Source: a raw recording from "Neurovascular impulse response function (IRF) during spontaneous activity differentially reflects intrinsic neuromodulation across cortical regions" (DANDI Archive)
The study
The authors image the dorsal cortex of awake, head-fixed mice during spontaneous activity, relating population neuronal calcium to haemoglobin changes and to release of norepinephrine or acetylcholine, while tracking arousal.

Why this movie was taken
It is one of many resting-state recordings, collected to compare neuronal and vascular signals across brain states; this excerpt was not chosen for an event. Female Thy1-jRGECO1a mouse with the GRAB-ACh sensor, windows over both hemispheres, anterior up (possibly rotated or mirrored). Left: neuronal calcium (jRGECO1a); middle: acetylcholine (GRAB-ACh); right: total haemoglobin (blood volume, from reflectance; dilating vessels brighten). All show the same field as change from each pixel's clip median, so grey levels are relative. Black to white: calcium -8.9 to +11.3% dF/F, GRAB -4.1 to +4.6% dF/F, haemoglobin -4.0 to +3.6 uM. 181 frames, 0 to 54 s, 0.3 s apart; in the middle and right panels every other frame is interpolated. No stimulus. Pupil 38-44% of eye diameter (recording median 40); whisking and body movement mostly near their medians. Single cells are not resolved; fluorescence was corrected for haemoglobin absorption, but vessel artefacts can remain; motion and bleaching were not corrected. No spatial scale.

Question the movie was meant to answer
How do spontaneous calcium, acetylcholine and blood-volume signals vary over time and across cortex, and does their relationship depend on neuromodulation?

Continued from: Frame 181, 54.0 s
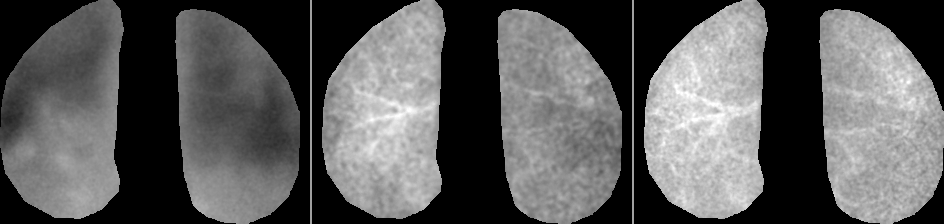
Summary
In awake cortex, pyramidal neurons change regional activity within fractions of a second, while blood vessels follow more slowly and over wider areas. Calcium moved among mostly mirrored anterolateral, lateral, anteromedial and posterior territories, and the two hemispheres' averages were closely correlated (r about 0.92). This suggests callosal or shared subcortical drive, but strength and place sometimes differed: one hemisphere burst about twice as strongly at 14.1 s, the other burst more laterally at 15.9 s, and the two restarted in different places at 37.2 s. Near-global silences and bursts also alternated, most sharply at 24.6 to 24.9 s.

Blood volume refilled from a low state at 0 to 2.4 s, then repeatedly rose and fell. Across the clip, local calcium was best related to blood volume about 0.6 to 1.8 s later (peak r about 0.4 to 0.55). Dilation followed activity at 9.6, 15.6, 28.2, 30.6, 45.0, 48.0, 51.6 and 53.4 s; low-volume states often followed neuronal quiet, as at 33.0 s. Some refilling began no later than the visible activity, so slower vascular tone probably contributes. The final broad dilation was relaxing by 54.0 s.

Acetylcholine probably changed mostly in broad, brief steps, rising around 3.6, 16.8 and 36.0 s and dipping at 12.6 and 40.8 s. Medially weighted rises at 22.8 s and, most clearly, 31.2 s are the best candidates for regional release. Elsewhere GRAB-ACh copied blood volume at no delay, vessels included, probably through overcorrected absorption, or copied calcium at the same sample, probably through crosstalk; in a similar microscope jRGECO1a contributed 3 to 9% of the light excited for the green sensor (PMC11177117).

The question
The movie answers this partly. It clearly shows fast, regional calcium and slower blood volume, with coupling best supported when location matched: the lopsided burst at 14.1 s and same-side dilation at 15.6 s, and sustained anterolateral activity at 43.8 to 46.2 s with anterolateral dilation. Coupling varied: brief bursts at 4.5, 21.6 and 28.2 s brought little dilation where they were strongest, and the strong 15.9 s burst only a small one. Acetylcholine clearly separated from both other signals at 31.2 s. It did not visibly lead blood volume, but the shared absorption error makes that a weak test.

Whether neuromodulation changes coupling is not answered. Pupil size varied little, norepinephrine was not measured here, acetylcholine was not manipulated, and events were few.

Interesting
1. At 14.1 s one hemisphere burst about twice as strongly as the other, then mirroring returned. This could reflect one-sided sensory or thalamic input, or a brief failure of callosal balance. The event is clear, its cause unknown. Test: record whisking on each side and silence callosal or thalamic input.

2. At 31.2 s acetylcholine surged across both hemispheres, most medially, as calcium fell below median and around the time of the clip's largest, still small, body movement. A brief arousal may have driven release, which might recruit inhibitory interneurons or suppress recurrent excitation. Confidence is moderate, since the peak is one measured sample. Test: image faster with a non-binding GRAB control, record interneurons, and stimulate basal forebrain axons.

3. A rounded central-posterior zone repeatedly fell quiet on both sides (3.0, 6.9, 24.3, 32.7 and 36.9 s). It may be a functional network that disengages together. Recurrence is fairly convincing; the low GRAB-ACh over it at 37.2 s is explained by crosstalk and blood volume, so no cholinergic link is shown. Test: map sensory areas, check recurrence across mice, and measure acetylcholine without a red calcium indicator.

